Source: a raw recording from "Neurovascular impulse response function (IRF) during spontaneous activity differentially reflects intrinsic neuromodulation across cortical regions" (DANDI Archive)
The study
The authors image the dorsal cortex of awake, head-fixed mice during spontaneous activity and ask whether the coupling between neuronal activity and blood vessels depends on neuromodulation and arousal, and whether it differs across cortical regions.

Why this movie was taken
It is one of many such runs, not chosen for its content, and may be uneventful. Female Thy1-jRGECO1a mouse, about 17 weeks old, no stimulus. One hemisphere is shown, front up, midline at left. Four simultaneous panels, brighter meaning more, left to right: neuronal calcium (jRGECO1a dF/F), norepinephrine (GRAB-NE dF/F), total hemoglobin change (blood volume), deoxyhemoglobin change. Each has its own fixed linear scale. Imaged at 10 Hz, 2 images averaged per frame (0.2 s); 188 frames, 0 to 37.4 s, cut from a longer run, in the half where pupil size varies most. Pupil diameter, recorded separately, is about 0.33-0.39 of eye diameter until about 15 s, then 0.24-0.29 (run median 0.23). Whisking stays low. Single cells are not resolved; black is outside the brain mask; vessel outlines or dimming in panels 1-2 can be artefacts; motion and bleaching are not corrected; scale not recorded.

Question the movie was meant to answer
How do calcium, norepinephrine and the two hemoglobin signals vary over time and across the cortex, and how do they relate to one another and to pupil size?

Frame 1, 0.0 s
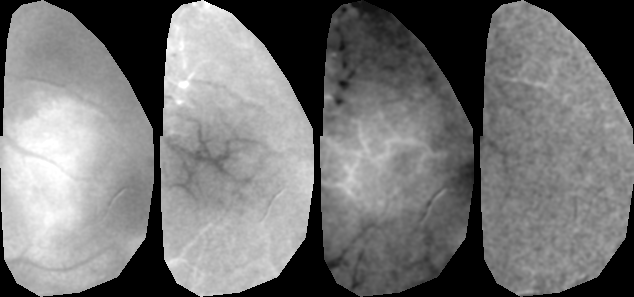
This is the dorsal cortex of one hemisphere in an awake mouse, where excitatory, mostly pyramidal neurons carry jRGECO1a and the calcium signal reports their pooled spiking and dendritic activity. Locus coeruleus axons release norepinephrine across the cortex, sensed here by GRAB-NE. In other work, active neurons and glia dilate arterioles within about a second or two, raising blood volume and usually washing out deoxyhemoglobin, while norepinephrine can excite neurons yet constrict vessels. The run asks how these influences combine without a stimulus.

The cortex begins in a relatively aroused state: the pupil is well above its run median, and norepinephrine is high over most of the hemisphere. Its dip along central vessels probably reflects hemoglobin absorbing the sensor's light, since total hemoglobin is high along the same branches. Neurons are most active in a broad medial territory from central to posterior cortex, probably medial somatosensory, parietal and retrosplenial areas, while frontal and lateral cortex are quieter. Blood volume is highest in central cortex, especially along branching surface vessels, probably dilated arteries, and lower frontally and posteriorly, so it overlaps the calcium only partly. Deoxyhemoglobin is nearly uniform. One frame cannot tell whether blood is following this activity or earlier activity.

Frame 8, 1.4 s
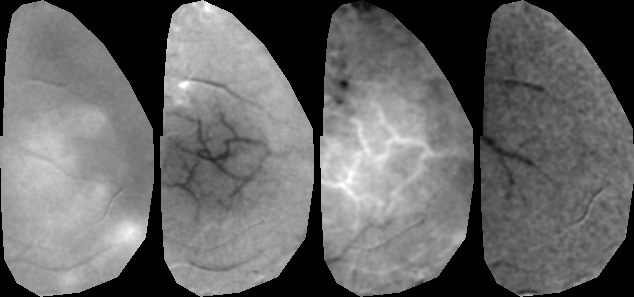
Blood is now catching up with neuronal activity that is already fading. Calcium in the medial territory falls within about a second, rebounds partly at 1.2 s, then drops again. A separate posterolateral patch, probably lateral visual or neighbouring temporal cortex, becomes active at the end, so neuronal activity is shifting between areas rather than simply stopping.

Meanwhile blood volume climbs steadily, first and most strongly along the central branching vessels and then in surrounding tissue. Deoxyhemoglobin starts to fall at about 1 s, across the hemisphere and most deeply in different vessels, including one running to the midline. This suggests dilating arteries deliver more oxygen than tissue uses, and oxygen-richer blood is reaching the veins. The order fits a vascular lag of a second or so behind calcium, though earlier activity or arousal could contribute.

The norepinephrine signal also declines, even frontally, but rising hemoglobin absorption probably explains part of this, so a true fall in release is uncertain.

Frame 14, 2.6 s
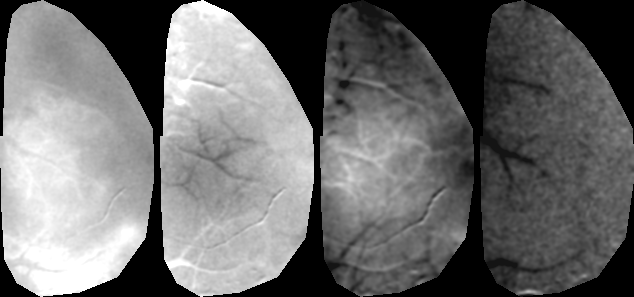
Neurons re-engage while the arteries give up blood, so calcium and blood volume now move in opposite directions. Medial calcium builds to a peak near 2.2 s, eases slightly, then strengthens again as posterior cortex, probably visual and retrosplenial, becomes strongly active within about 0.2 s. Frontal cortex stays comparatively quiet.

Blood volume falls from about 1.8 s, most clearly along the central arteries, and frontal and lateral tissue also darkens. The arteries are probably narrowing after the earlier calcium decline; dilation to this new burst would be expected later. Deoxyhemoglobin reaches its tissue low near 2.0 s and then partly recovers, but the draining veins stay low, consistent with oxygen-rich blood still passing out.

The norepinephrine signal rises, sharply by 2.6 s, including frontally. Release with renewed arousal could excite neurons and help constrict arteries, but less hemoglobin absorption also lifts this signal, and paired bright-dark vessel edges suggest slight brain motion at 2.6 s.

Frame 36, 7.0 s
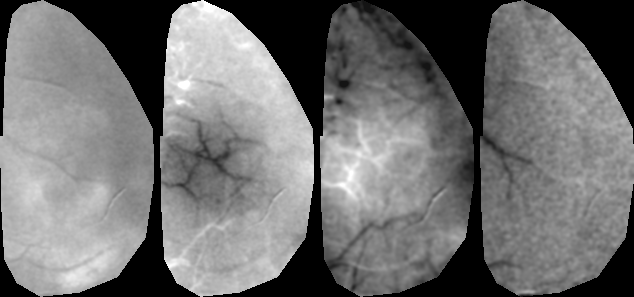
The arteries now deliver the delayed dilation expected after the neuronal burst. Neuronal activity first shifts forward: posterior cortex fades between 3.4 and 4.0 s while central medial cortex, probably somatosensory and adjoining motor areas, stays strongly active with a sharp lateral edge. It then weakens with smaller rebounds at 5.2 and 5.8 s, when a posterolateral patch is also active, and posterior cortex, probably visual, fires a separate burst at 6.4–6.8 s.

Blood volume is lowest near 3.2 s, at the calcium peak, and fills the central branches to a first peak at 4.2 s, about 1 s later; a second filling at 5.6–6.2 s follows the smaller rebounds. Deoxyhemoglobin falls as these branches fill, lowest near 5.6–6.4 s, then rebounds by 7.0 s as blood volume drops, consistent with oxygen delivery briefly exceeding use. By 4.2 s posterior cortex has gained as much blood as central cortex (about 1.9 and 1.7 µM), but frontal and lateral cortex gain 1.3–1.7 µM with far weaker calcium. A hemisphere-wide vascular drive is therefore probably added to local coupling.

The norepinephrine signal dims as the arteries fill and brightens frontally as blood drains, so absorption probably explains much of it. The pupil remains comparatively wide, giving no sign that arousal has collapsed.

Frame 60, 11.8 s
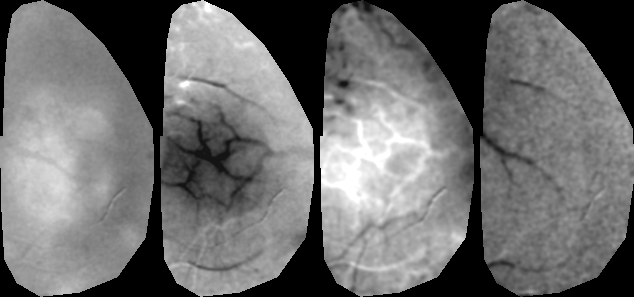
The arteries answer neuronal bursts so closely spaced that central cortex stays filled. At 7.8 s neurons across central medial cortex are strongly active while blood volume is near its low. Posterior cortex, probably visual, bursts at 8.0–8.4 s, and central neurons fire again at 9.0–9.2 s. Central branches begin refilling by 8.2–8.4 s and peak near 9.8 s, so the filling cannot be matched to one burst. Deoxyhemoglobin is lowest at 10.2 s, about 0.4 s after the blood peak, and a frontal vessel, probably a vein, joins the midline and posterior ones, so oxygen-rich blood is draining more widely.

Activity shrinks to a weak medial patch by 11.0 s as blood volume dips. Central neurons then fire a brief burst at 11.4 s, already fading by 11.8 s, when the arteries are fuller than before. A filling that starts this close to the burst is fast for neurovascular coupling alone. Frontal cortex fills and empties in step despite quiet neurons, suggesting a shared arousal-related or vasomotor drive.

The norepinephrine signal mirrors blood volume, bright at 7.8 s and dark centrally at 11.8 s, so absorption still obscures release.

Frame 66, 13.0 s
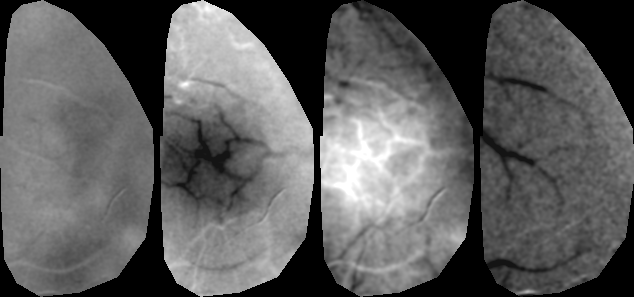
Oxygen-rich blood is now flushing through the cortex while the neurons finish another burst. Calcium in central medial cortex keeps building and merges across this territory by 12.2–12.4 s, then collapses within about 0.6 s, leaving only a faint posterolateral patch. Such a synchronous rise and stop suggests a shared network fluctuation.

Central arteries are already fullest near 12.0 s, so they are probably answering earlier bursts; frontal and lateral tissue then loses some blood while central cortex stays filled. Deoxyhemoglobin drops sharply between 12.0 and 12.2 s, and the frontal, midline and posterior veins remain deeply low through 13.0 s, consistent with sustained delivery exceeding oxygen use. The drop's abruptness may include slight motion, but its persistence supports real washout.

The central norepinephrine signal brightens from 12.2 to 12.8 s, then darkens at 13.0 s, although central blood volume changes little. Blood volume alone therefore explains it less well here; real release or calcium-channel crosstalk could contribute.

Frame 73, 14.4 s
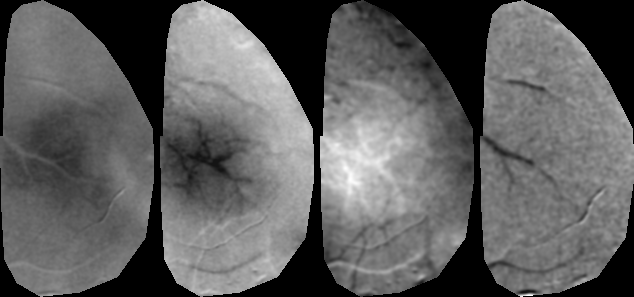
Neurons in central medial cortex now fall well below their earlier level, while the blood their bursts summoned is only beginning to drain. After a weak partial recovery at 13.2–13.4 s, calcium sinks to a distinct low over probable somatosensory cortex, deepest at 14.4 s. Hemoglobin absorption cannot readily explain this, since blood volume was higher earlier, when calcium was brighter; synchronous withdrawal of excitatory drive is likelier. Activity persists elsewhere: the posterolateral patch peaks near 13.4–13.6 s, then a lateral band lights up by 14.0 s and weakens.

The central arteries lose contrast after 13.6 s, roughly 1–2 s after the calcium collapse, though central tissue stays relatively full. Tissue deoxyhemoglobin climbs back from 13.0 s and the low-deoxyhemoglobin veins thin, so oxygen washout is fading, with veins recovering last. The midline vein's new brightness in the calcium signal is probably optical.

The norepinephrine signal lightens centrally as blood drains but dims slightly frontally, possibly reflecting reduced release.

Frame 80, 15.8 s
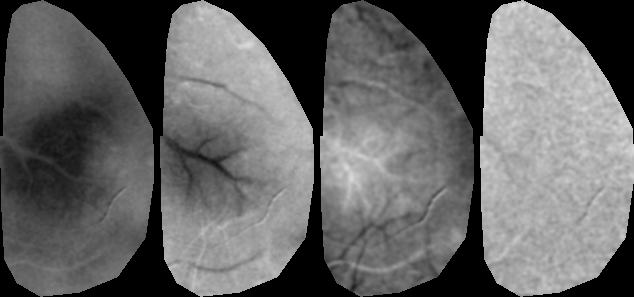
Central cortex is moving into a quieter, less perfused state as arousal wanes. Neuronal calcium sinks further, and its low spreads forward and laterally with a sharp curved edge. The territory that fired together in the earlier bursts now falls silent together, probably as shared excitatory drive is withdrawn. A lateral patch, perhaps secondary somatosensory or auditory cortex, flares at 14.6–14.8 s and fades by 15.4 s, so the quieting is regional.

The central arteries give up most of their extra blood: their excess over tissue, about 1.5 µM during the bursts, is down to about 0.5 µM, as expected of narrowing after the calcium collapse. The tree that remains visible is the venous one running to the midline. Deoxyhemoglobin rises across the whole hemisphere, fastest between about 14.6 and 15.2 s, and the veins lose their low-deoxyhemoglobin contrast by 15.6 s: the oxygen washout has ended. Because this rise is nearly uniform while the calcium low is local, falling delivery probably matters more than local oxygen use.

The pupil narrows at about this time, but calcium began falling earlier. The norepinephrine signal still lightens in central tissue, consistent with less blood absorption. Frontally it is now almost 2% lower than at 12.8 s although blood volume there is the same, so norepinephrine release is probably falling too, with bleaching a weaker alternative.

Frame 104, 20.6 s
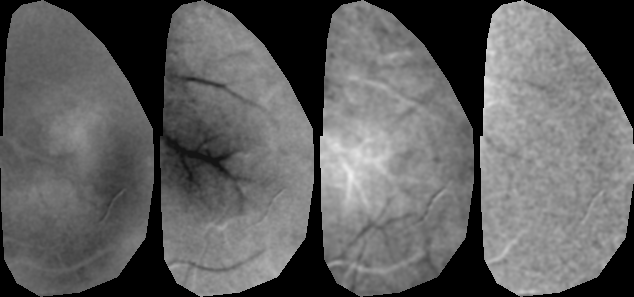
The cortex trades activity between regions as the pupil stays narrower. At 16.6 s frontal neurons, probably secondary motor cortex, and a lateral patch, perhaps secondary somatosensory, flare together while central cortex stays silent, suggesting long-range linked networks. Both flares are over by 17.4 s, when central calcium partly recovers. It sinks again at 18.2–19.0 s, and an anterolateral band, perhaps face or mouth sensorimotor cortex, flares at 19.2 s before central neurons re-engage medially by 19.8 s and farther forward by 20.6 s.

The flares are followed by local filling. A short frontal vessel gains about 4.5 µM of blood by 18.0 s without differing from its surroundings in deoxyhemoglobin, so it is probably an artery; it starts to fill by 16.0 s, before most of the burst, so a shared drive may contribute. Frontal and lateral tissue gains about 1.4 µM, more than central or posterior cortex. Central tissue fills again at 20.6 s, after the medial rebound, but its arteries stand out far less than during the early bursts. Deoxyhemoglobin falls at 18.2 s, recovers by 19.8 s and falls again, tracking each filling.

The norepinephrine signal dims across the hemisphere, already somewhat at 19.0 s when frontal blood volume is only modestly raised. Reduced release probably contributes, alongside absorption and possible bleaching.

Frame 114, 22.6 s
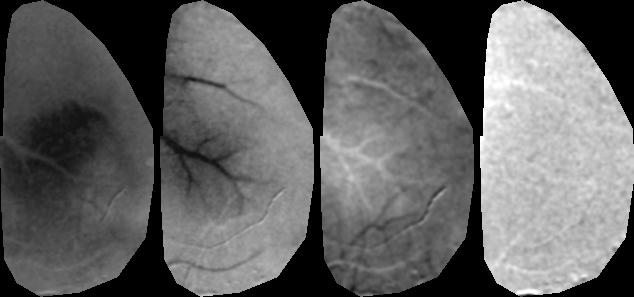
Central cortex falls silent again, and blood and oxygen supply follow it down. Neuronal activity first passes to a brief frontal patch and a posteromedial one at 21.0 s. From 21.2 s calcium sinks over probable somatosensory cortex, reaching a deep low with a sharp front edge by 22.6 s. With blood volume falling, added absorption cannot explain this; withdrawal of shared excitatory drive, favoured by lower arousal, is likelier.

Blood volume stays high until about 21.6 s, then drains, consistent with the delay after calcium. Deoxyhemoglobin is low around 21.0–21.2 s, then rises across the hemisphere, steeply by 22.6 s, suggesting waning delivery everywhere despite local silencing. The frontal vessel switches from below to above its surroundings, as expected of a vein. The tree now prominent in central cortex does the same and converges on the midline, so it is venous. It is distinct from the branching arteries that dominated the early bursts, whose blood now barely exceeds that of the tissue.

The norepinephrine signal brightens centrally as blood drains, so renewed release is not established.

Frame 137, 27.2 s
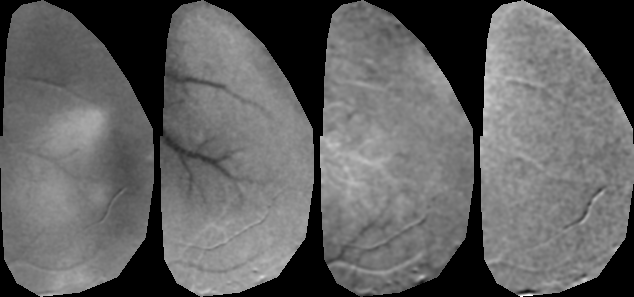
Neuronal activity swaps between areas, and central cortex comes out of its long silence. Calcium over probable somatosensory cortex stays at the bottom of the displayed range until 25.2 s. A lateral patch flares alone at 23.6 s, then a lateral and a weaker frontal patch flare together at 24.6 s, repeating the pairing seen at 16.6 s. By 25.6 s the lateral patch has faded and posterolateral cortex turns low while central neurons re-engage. Their activity dips at 26.0 s and builds to a strong, sharp-edged patch and a broader posteromedial one by 27.2 s. Frontal and lateral areas are probably linked by long-range connections; that they compete with central cortex is only a guess.

Blood volume eases centrally until about 25.6 s and deoxyhemoglobin stays high, so the quiet cortex is less well supplied. Deoxyhemoglobin then falls across the hemisphere from 26.2 s, steeply by 27.2 s, as central and frontolateral tissue gains about 1 µM of blood or more. The frontal vein remains above its surroundings, as if fresh oxygen has reached tissue first. The central recovery could drive its own filling, but the breadth of the oxygen change suggests a shared vascular drive too.

The norepinephrine signal stays low and nearly flat, giving no sign of renewed release.

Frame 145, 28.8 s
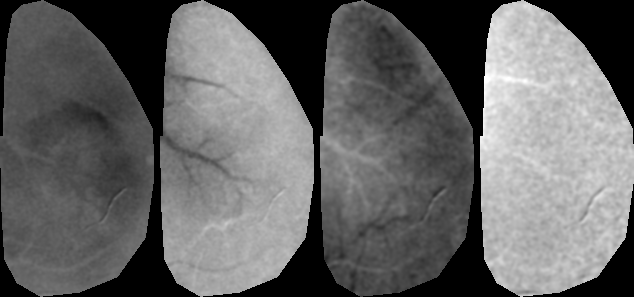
Central neurons end their burst together, and the blood it probably summoned fills the central vessels before the whole hemisphere drains. Calcium in the strong central patch fades from 27.4 s and becomes a broad low by 28.0–28.2 s, with a sharp front edge by 28.6 s; posterior cortex flares briefly at 28.4 s. The medial part of the low partly recovers at 28.8 s, while the front edge and lateral cortex stay low. The speed and shared boundary again favour loss of common excitatory drive.

Central blood volume is highest near 27.8 s, about 0.6 s after the calcium peak and 2 s after these neurons began re-engaging. It then falls by roughly 1.5–2 µM everywhere within a second, reaching its lowest values in frontal and lateral cortex, and deoxyhemoglobin rises everywhere, steeply by 28.8 s, with the frontal vein above its surroundings. Oxygen delivery is probably waning through widespread arterial narrowing, since frontal calcium changes little.

The norepinephrine signal brightens across the hemisphere from 28.0 s as blood drains. Release could promote this constriction, but the two change together with no clear lead, so the falling blood volume unmasking the sensor is the simpler explanation.

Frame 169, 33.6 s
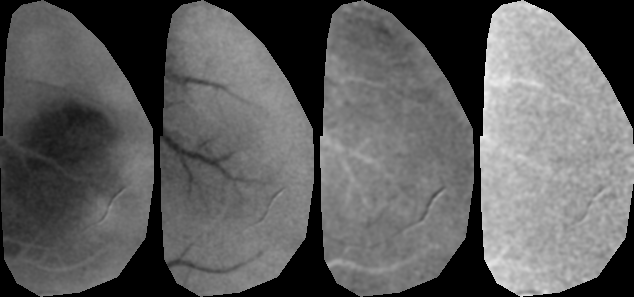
Central cortex stays mostly silent, broken by one short burst. Neurons in probable somatosensory cortex are broadly low at 29.6 s, fire strongly together at 30.4 s with weaker medial and posterior recruitment, and are low again by 31.2 s. The low deepens at 32.0 s, eases at 32.6 s, then returns sharp-edged at 33.6 s while lateral cortex is more active. This brief, shared firing from a silent background resembles an up state, probably favoured by lower arousal.

Blood follows these swings poorly. The hemisphere fills by 29.8 s with central neurons low, drains through and after the burst until 31.2 s, most in frontal and posterior cortex, and refills by 33.4–33.6 s. That last refill comes about 3 s after the burst and is broad, so shared vasomotor drive is likelier than coupling. Deoxyhemoglobin peaks at 29.2 s, falls by about 2 µM as the first filling arrives, then climbs to a second peak near 32.8 s and falls as blood returns. A further single-frame drop at 30.2 s is too brief for oxygen use or washout and is probably motion. At 29.6 and 31.2 s the frontal vein, central trunk and posterior vessel stand above tissue, as expected of veins.

The norepinephrine signal largely mirrors blood volume, so changes in release remain unresolved.

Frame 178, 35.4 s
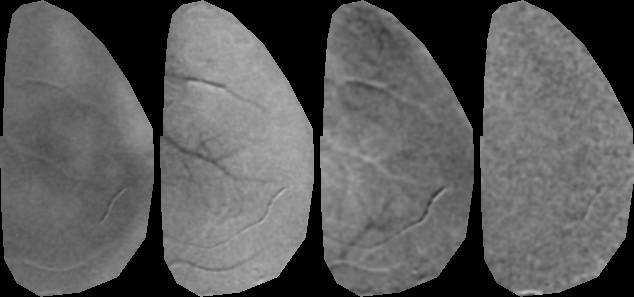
Central neurons break out of their silence abruptly, and fresh oxygen arrives as tissue refills. The low over probable somatosensory cortex persists at 34.0 s, with frontal and lateral patches active, then lifts by 34.2–34.4 s as a lateral band becomes the low. Activity thus switches again between central and lateral areas. The central recovery is brief: calcium dips by 34.8–35.0 s and eases back by 35.4 s.

The refill seen at 33.6 s does not last. Blood volume falls to 34.4 s, most in a branching frontolateral vessel with little deoxyhemoglobin contrast, so probably a constricting artery. Tissue then refills to 35.2 s, about 1 s after the central recovery; deoxyhemoglobin falls by about 1.6 µM from 34.6 s, and the veins lose about half their contrast. The refill's breadth suggests vasomotor rebound as well as coupling to the brief burst. A further whole-hemisphere deoxyhemoglobin drop of about 1 µM in the last 0.2 s comes as blood volume falls slightly, too abrupt for washout, so motion probably contributes.

The norepinephrine signal brightens with calcium at 34.2 and 35.4 s. The first rise fits blood loss; the second exceeds it but shares the frame with that abrupt deoxyhemoglobin drop, so release is not established.

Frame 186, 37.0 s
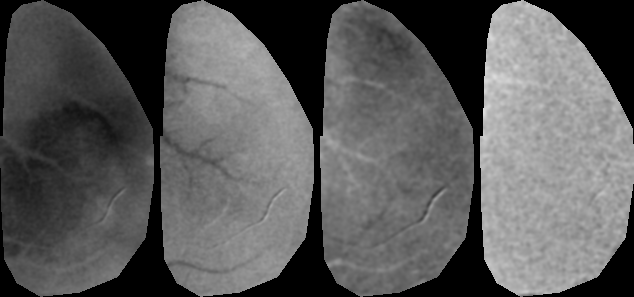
Central neurons fire one last brief burst, then fall into one of their deepest silences. Calcium flares over probable somatosensory cortex at 35.6 s as the lateral patch goes quiet, shrinks to a small core by 36.0 s and is gone by 36.4 s. Small anterolateral and then posterolateral patches remain active, while by 37.0 s the low reaches medially, posteriorly and into frontolateral cortex, keeping its sharp front edge. Loss of shared excitatory drive again fits best, since blood volume changes too little to mask the sensor.

Deoxyhemoglobin jumps back by 1.4 µM across the hemisphere within 0.2 s of 35.4 s, so the dip in that one frame was probably motion rather than washout. It then sits near 0.7–1.1 µM, about half its level at 34.6 s, with frontal and central veins only modestly above tissue, so some of the preceding oxygen delivery persists. Central blood volume rises by about 0.5 µM to a small peak at 36.4 s, roughly 0.8 s after the burst, with a slight dip in deoxyhemoglobin. This fits a weak vascular answer to the burst, although lateral tissue fills a little too.

The norepinephrine signal stays fairly high as calcium collapses, so calcium crosstalk cannot dominate it.

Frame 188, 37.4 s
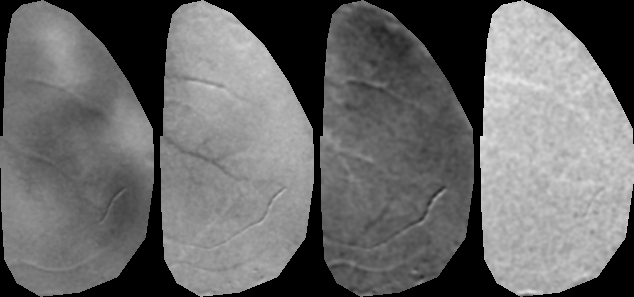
Neuronal activity returns across the cortex within 0.4 s, while blood supply moves the other way. Posterior neurons, probably visual, flare first at 37.2 s as lateral calcium rises and central cortex stays deeply low. By 37.4 s that flare has faded, frontal and lateral patches are active together, and posteromedial calcium has recovered while posterolateral cortex turns low. Frontal and lateral areas are probably linked, as at 16.6 and 24.6 s. This time the central low largely lifts as they flare, so the switching between central and lateral areas is not strict; a broad excitatory input may be recruiting regions in sequence.

Blood volume falls across the hemisphere, most in frontal cortex, and deoxyhemoglobin edges up with the frontal vein above tissue, suggesting reduced delivery. The small refill after the 35.6 s burst is over, and the movie ends before the vessels could answer this activity.

The norepinephrine signal brightens slightly, but blood loss and motion, suggested by paired vessel edges, leave release unresolved.

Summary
In this awake cortex, shared excitatory input probably drives groups of pyramidal neurons together. Their activity helps dilate arteries, while arousal and vasomotion also shape blood supply.

With the pupil wide (0–15 s), neurons in central medial cortex fired repeated bursts (0, 2.2–3.6, 7.8, 9.0, 11.4 and 12.2–12.4 s). A lattice of central arteries filled about 1–1.5 s behind them, and by 11.8 s closely spaced bursts kept central cortex full. Deoxyhemoglobin fell in tissue and especially in veins, as expected when oxygen delivery exceeds use.

Central calcium collapsed from 12.4 s. By 15.8 s the arteries had lost about two thirds of their excess blood and deoxyhemoglobin had risen by some 4 µM, as the pupil narrowed. The state never reversed. Central neurons spent long periods silent (13.8–19.4, 21.6–25.2, 28–30 and 30.8–34 s), broken by brief bursts or partial recoveries, while frontal, lateral and anterolateral cortex flared. Central arteries ended barely fuller than tissue. Blood volume still swung, often across the hemisphere, but followed local bursts less reliably.

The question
The movie answers this partly. Central calcium leads blood volume by about 1–1.6 s before 14 s and 0.6–0.8 s later, with moderate correlation (about 0.45–0.65), and deoxyhemoglobin follows blood volume, inverted, by 0.4 s. Published blood volume in resting awake mice lags spiking by about 1.2 s (PMC7758068). Coupling varies by region and time. After the 2.2–3.6 s burst, posterior cortex gained as much blood as central cortex, but frontal and lateral cortex filled nearly as much with weak calcium. Frontal and lateral cortex filled most after their own flares at 16.6–17.2 s. After the 30.4 s burst blood volume fell, and after the 35.6 s burst it rose only slightly.

The narrower pupil accompanies weaker central calcium, less central blood and more deoxyhemoglobin. Fast norepinephrine changes mirror blood volume with no lag (correlation about −0.85, and −0.55 to −0.86 in four other runs of the study), as hemoglobin absorption would. Beneath them the signal falls by about 3% between roughly 12 and 20 s and then stays low, following the pupil; frontally it drops almost 2% from 12.8 to 15.8 s at unchanged blood volume. This step is unlike steady bleaching and suggests less release, as in other work where noradrenergic axons track the pupil (PMC10238096). One pupil transition cannot establish causation.

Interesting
1. Central neurons fall silent together behind a sharp front edge that returns to the same place (15.8, 22.6, 28.8, 33.6, 37.0 s). This could be a local down state bounded by thalamic input or area borders. The pattern is fairly certain; the cause is a guess. Sensory mapping, with electrodes in cortex and thalamus, would test it.

2. Frontal and lateral patches flare together (16.6, 24.6, 37.4 s), and their fast calcium changes correlate throughout (about 0.7–0.8). Central and lateral cortex are nearly uncorrelated after 15 s rather than opposed, so strict alternation is not supported. Shared input or connections between motor and secondary sensory areas could explain the pairing. Longer runs, tracing and silencing one patch would test it.

3. Blood volume and deoxyhemoglobin swing across the hemisphere without matching local calcium (28.8, 29.8, 31.2, 33.6 s). Vasomotion, or constriction by norepinephrine, could override local coupling. The mismatch is fairly certain, apart from single-frame deoxyhemoglobin drops at 30.2 and 35.4 s that are probably motion; the mechanism is uncertain. Imaging arteriole diameter with motion correction, blood pressure recording and adrenergic block, or locus coeruleus silencing, could separate these.

